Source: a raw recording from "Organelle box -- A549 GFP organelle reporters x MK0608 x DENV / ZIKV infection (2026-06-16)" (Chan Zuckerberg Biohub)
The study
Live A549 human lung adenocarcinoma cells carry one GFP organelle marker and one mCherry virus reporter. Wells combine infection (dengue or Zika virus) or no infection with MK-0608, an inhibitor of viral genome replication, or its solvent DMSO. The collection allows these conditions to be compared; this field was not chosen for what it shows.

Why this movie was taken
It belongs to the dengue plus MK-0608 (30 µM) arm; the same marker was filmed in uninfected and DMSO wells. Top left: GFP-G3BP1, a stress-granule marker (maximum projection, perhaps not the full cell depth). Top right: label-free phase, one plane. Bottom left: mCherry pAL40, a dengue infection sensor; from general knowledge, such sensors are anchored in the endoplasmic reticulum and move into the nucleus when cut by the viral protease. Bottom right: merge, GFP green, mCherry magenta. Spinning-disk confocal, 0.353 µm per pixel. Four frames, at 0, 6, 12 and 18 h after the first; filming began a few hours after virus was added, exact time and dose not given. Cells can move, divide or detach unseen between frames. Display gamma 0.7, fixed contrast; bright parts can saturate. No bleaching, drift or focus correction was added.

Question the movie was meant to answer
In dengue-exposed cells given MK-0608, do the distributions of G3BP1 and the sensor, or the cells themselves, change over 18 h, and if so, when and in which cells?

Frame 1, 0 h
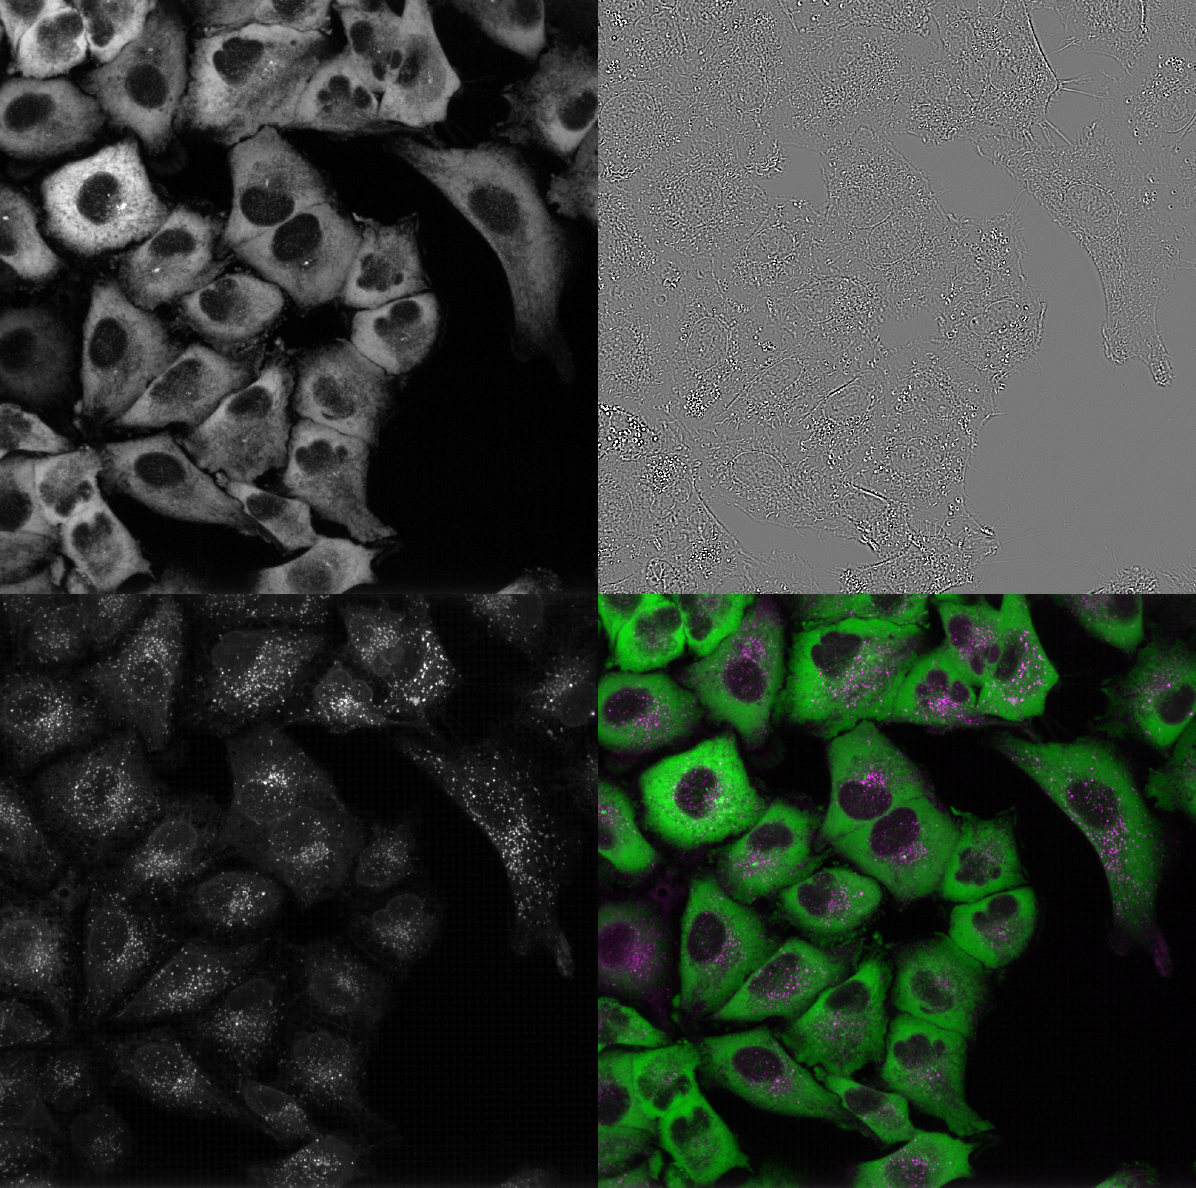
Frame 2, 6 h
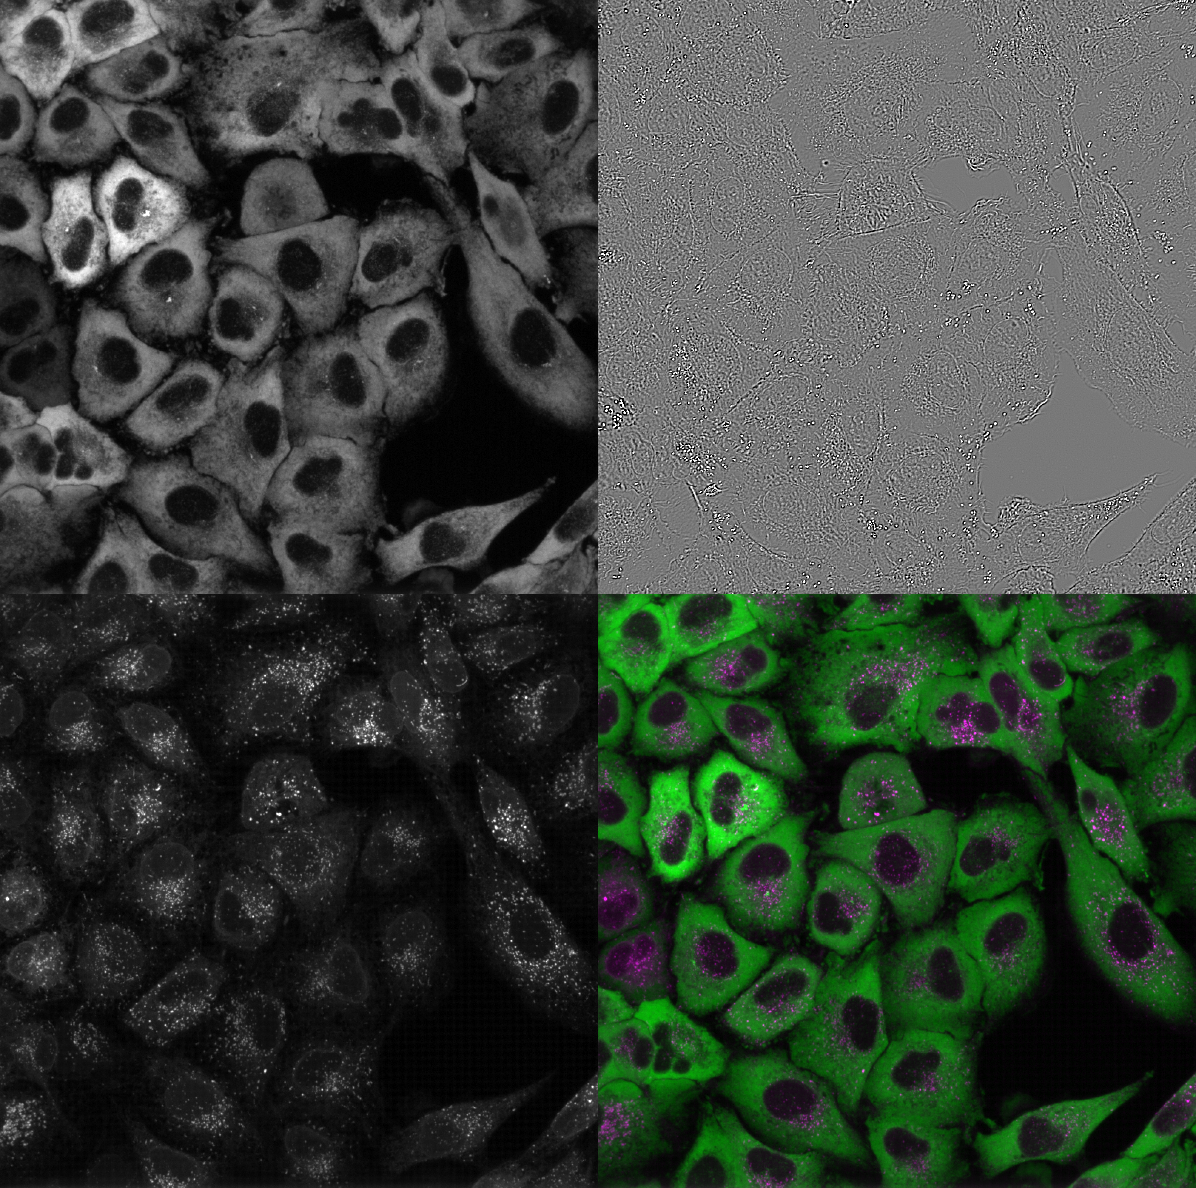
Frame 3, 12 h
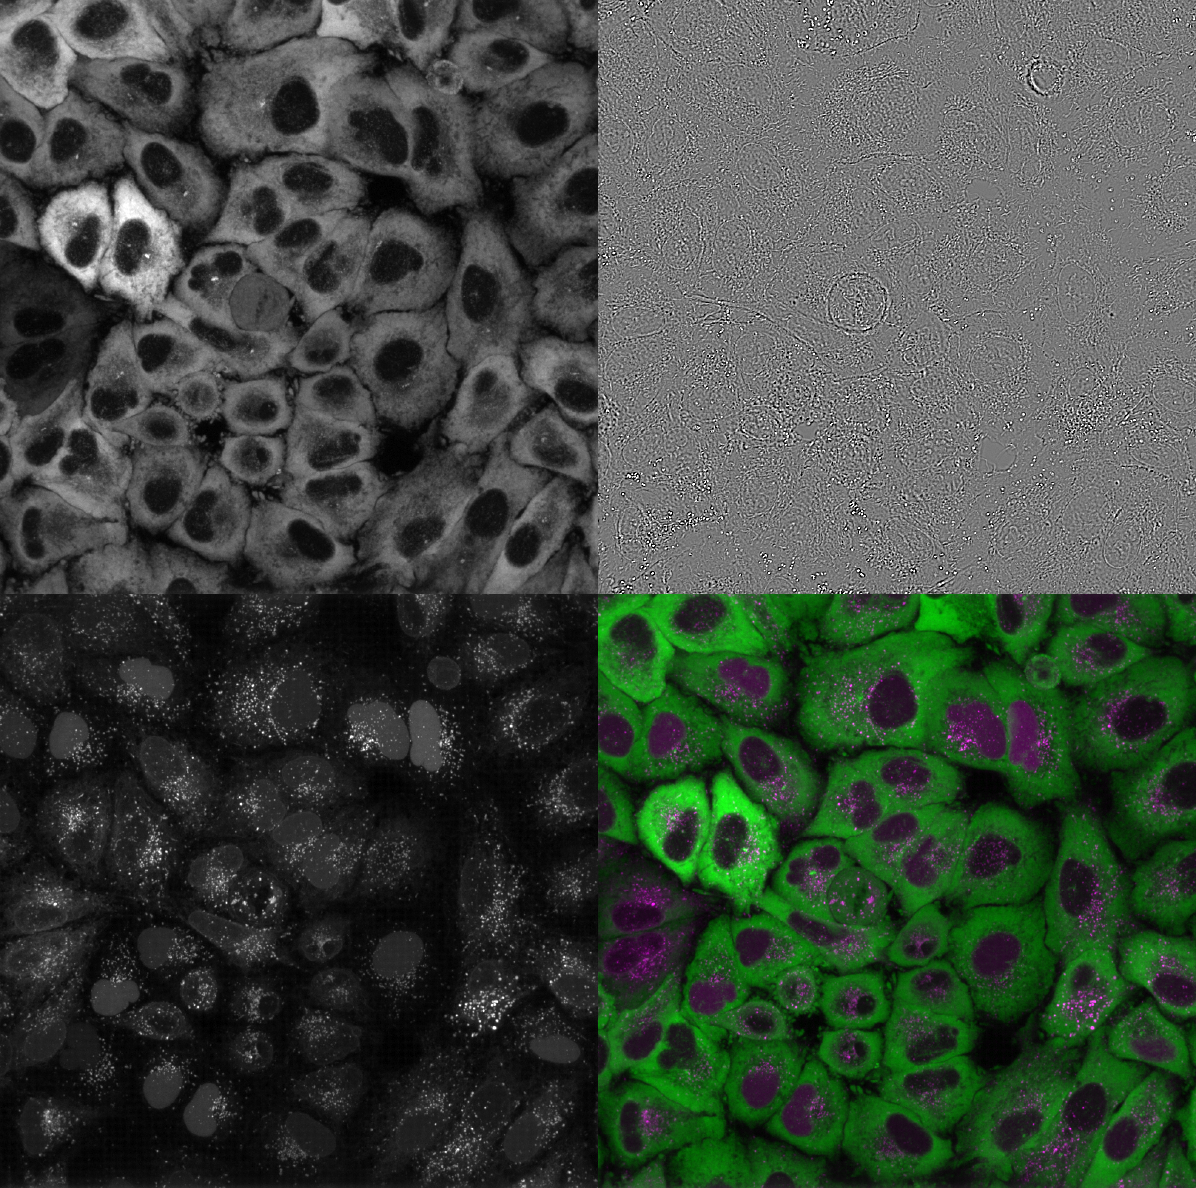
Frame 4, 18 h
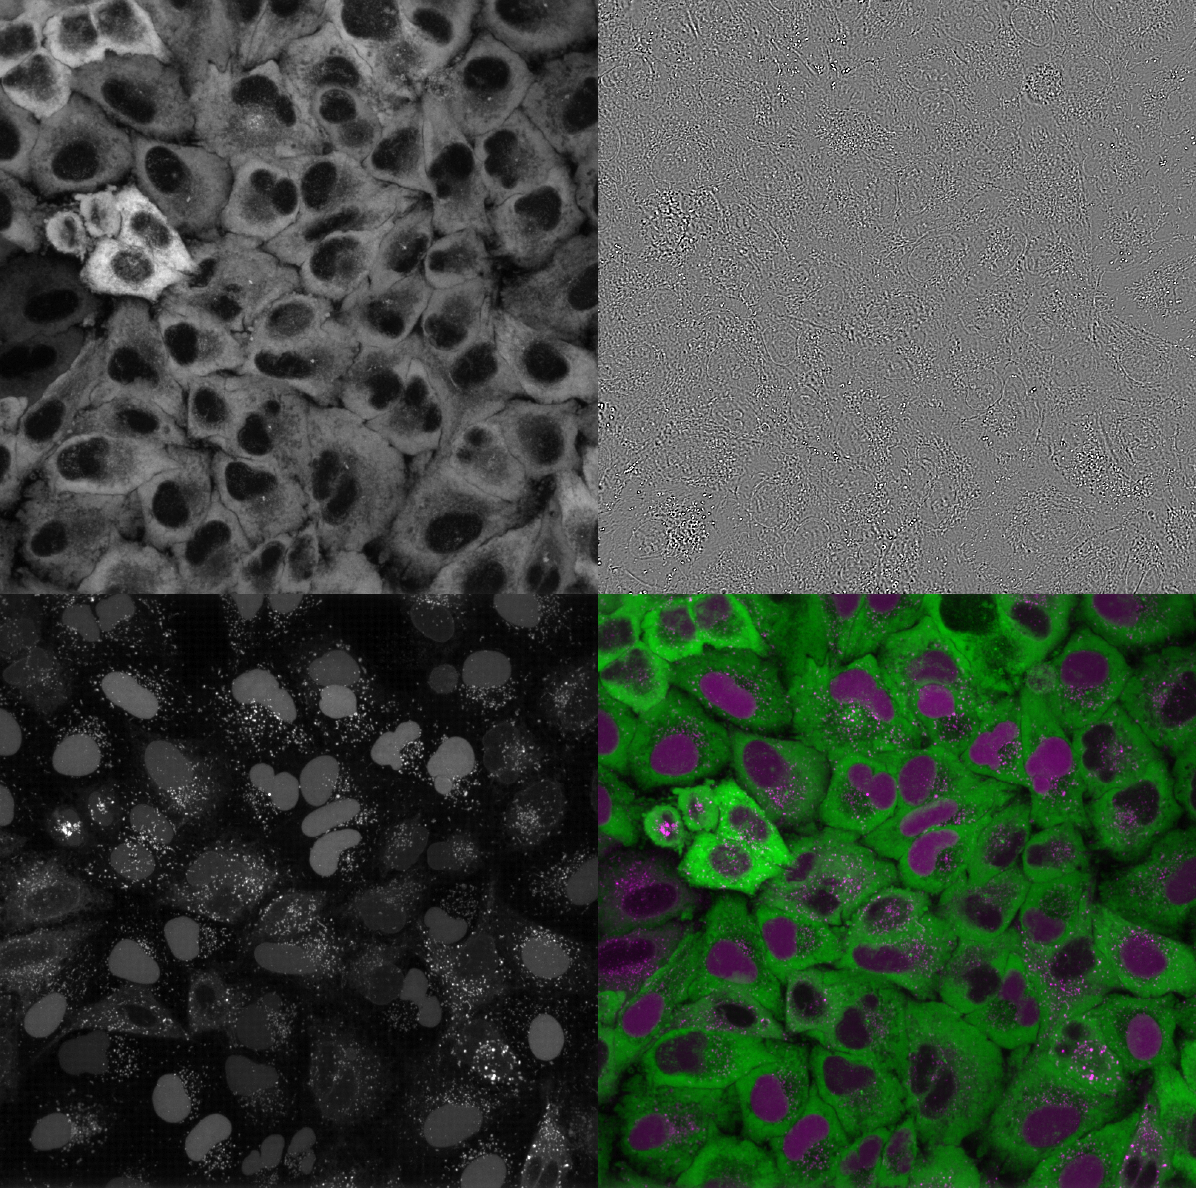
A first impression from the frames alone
Protease sensor switches late but then spreads to most cells despite the replication inhibitor. The frames show no strongly filled nuclei at 6 h, about a dozen of roughly fifty filled at 12 h, and about forty of roughly sixty at 18 h, many of them brighter, with loss of ER haze in filled cells. Uninfected fields with or without drug do not do this, and the dengue DMSO field starts earlier. Inference: the block delays protease build-up rather than preventing it. Either residual replication passes a threshold, or protease from incoming genomes slowly works through the sensor pool. The sharp 12-18 h rise could also reflect drug depletion or a second round of infection. Most brightly filled nuclei still exclude G3BP1 sharply, which argues against general nuclear leakage.

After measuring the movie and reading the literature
Antiviral well: dengue sensor fires late, not never
In one dengue-exposed well given a drug against viral genome copying, a sensor for a viral enzyme still moved into about two thirds of the nuclei measured by 18 hours, roughly six to seven hours later than in the one infected well without drug; that the drug caused the lag is likely but untested.

What cannot be tested comes first. There is one well per condition, no viral RNA or NS3, no dose series, no replication-dead virus and no uncleavable sensor. The cause of the lag is therefore inferred.

What is seen: the mCherry dengue sensor starts as an ER-like haze, nuclear rim and perinuclear puncta, and by 18 h many nuclei are evenly filled, with less haze around them and puncta remaining. Clearly filled nuclei (nucleus/cytoplasm above 3) number 0 of 29 at 6 h, 11 of 41 at 12 h and 32 of 48 at 18 h, so the first reader's estimates were good. A second field of the same well gives 3/45, 0.38 and 48/64. In uninfected fields with and without drug the 18 h counts are 1/42 and 1/52. Two fields of the one dengue-plus-DMSO well reach 0.74 and 0.95 already at 12 h. All fields, including uninfected ones, show 0.07-0.14 at 0 h, which I take as false calls.

Because nuclei were first chosen by G3BP1 exclusion, I repeated the segmentation without GFP. Flat bright sensor objects in the main field at 18 h had a median G3BP1 nucleus/cytoplasm of 0.17, with 5 of 38 above 0.4. Filled nuclei are thus mostly not leaky. The haze loss compares different cells, since cells were not tracked.

The lag at half-maximum is 6.0-7.4 h depending on the cut (5.1-8.3 h at ratio 3). That interval covers cells, not wells, and the two DMSO fields alone differ by about 2 h. A difference in virus dose or timing between wells could mimic the lag.

The 12-18 h rise with drug is no steeper than the 6-12 h rise without it, so drug exhaustion or a second round is not required. Clustering does not settle this: it is clear in the second drug field, absent in the main field and present from 6 h in the DMSO field tested. Projection cannot produce ratios above 3 with a falling cytoplasm.

The best explanation is ordinary: partial inhibition. The compound has reported EC50 values of 5-15 µM against dengue and related viruses and is called relatively weak, so some replication should persist at 30 µM. Cleaved sensor accumulates, so slower protease build-up appears as delay (inference). Protease from incoming genomes alone remains possible.

No paper comes with the record. The nearest work I opened shows a protease sensor with graded inhibition by a sister nucleoside and an ER-anchored reporter entering nuclei from about 8 h. Only the per-nucleus time course with this drug is left as new. Its use is a caution: in this well the drug arm looks like "delayed infection", not "no infection signal".

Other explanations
1. Well D3 received less virus or was infected later, with little drug effect. Segmented starting cells are similar (22 and 24 against 26 and 14), but drug fields hold more cells at 18 h (48 and 64 against 44 and 33). Not excluded; ~18%.
2. Protease translated from incoming genomes only. For: a polymerase inhibitor does not block the first translation (established knowledge). Against, weakly: the rise resembles the shifted DMSO curve. Not excluded; ~12%.
3. Drug depletion or late activation. The drug-arm 12-18 h rise is no sharper than the DMSO 6-12 h rise, so it is not needed. Not excluded; ~8%.
4. Second round of infection. In its favour: filled neighbours cluster in D3_9 at 12 and 18 h (correlation 0.43 and 0.43, p 0.001 and <0.001; 0.28, p 0.05 at 6 h). Against: no significant clustering in the main field (0.16 and 0.12, p 0.15 and 0.18), and similar clustering in DMSO field C3_7 from 6 h (0.37 to 0.50, p 0.03 to 0.003), so it may reflect sister cells or local differences. C3_11 was not tested. ~7% as main cause.
5. Drug toxicity or general nuclear leakage. Against: uninfected + drug 1/42 filled; sensor-only objects have median G3BP1 nucleus/cytoplasm 0.17, with 5 of 38 above 0.4 at 18 h, apparently including cell bodies caught by the mask. <3%.
6. Imaging artefact. GFP is a maximum projection; how mCherry was reduced is not stated. Projection can add ER above a nucleus and raise a ratio towards 1, but cannot give ratios above 3 with cytoplasm falling. Contrast is shared and uninfected wells stay flat. <2%.
(Rivals overlap; the figures need not sum to one.)

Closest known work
Nearest: PMC5697845 (opened, passages): NS3-protease NLS sensor in BHK-21-based cells; the related nucleoside 2'-C-methyladenosine gives a dose-dependent, graded fall in dengue readout by 24 h. Same: protease sensor plus nucleoside inhibitor. Differs: endpoint colour assay used to measure virus, no time course per cell.
PMC9640912 (opened, passages): FlavER, an ER-anchored dengue protease reporter moving to nuclei from ~8 h post infection, absent in mock; catalytically dead NS2B3 gives none. Differs: U2OS/Huh7 cells; no replication inhibitor found in the passages read.
PMC4862633 (opened, passages): the same drug against Zika; quotes EC50 of 5-15 µM for dengue and other flaviviruses, delays disease in mice, relatively weak. Differs: Zika, Vero cells, no protease sensor.
PMC7354628 (abstract only): dengue protease alters nucleoporins, a possible leakage route.
Left as new: only the per-nucleus time course of this drug with an ER-anchored dengue sensor in A549 cells.

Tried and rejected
A first segmentation using only G3BP1 holes included gaps between cells and gave lower filled fractions (main 0.20 and 0.44, D3_9 0.33 and 0.56 at 12 and 18 h; C3_7 0.58 at both, C3_11 0.73 then 0.66), with the same order and lag. Adding a sensor-brightness mask called Golgi-like bright zones and thin cells "filled" even in uninfected wells (0.10-0.32 at ratio >3); requiring low nuclear G3BP1 cut this to 0.00-0.05 after the first frame but left 0.12 at 0 h. That filter makes G3BP1 exclusion circular, so it was retested with sensor-only segmentation, which also shows false cell-body objects and misses some touching nuclei. Raising the minimum area to 600 pixels kept the pattern (main 0/28, 11/38, 32/45). A check returned no output. Cells were not tracked across 6-h gaps.

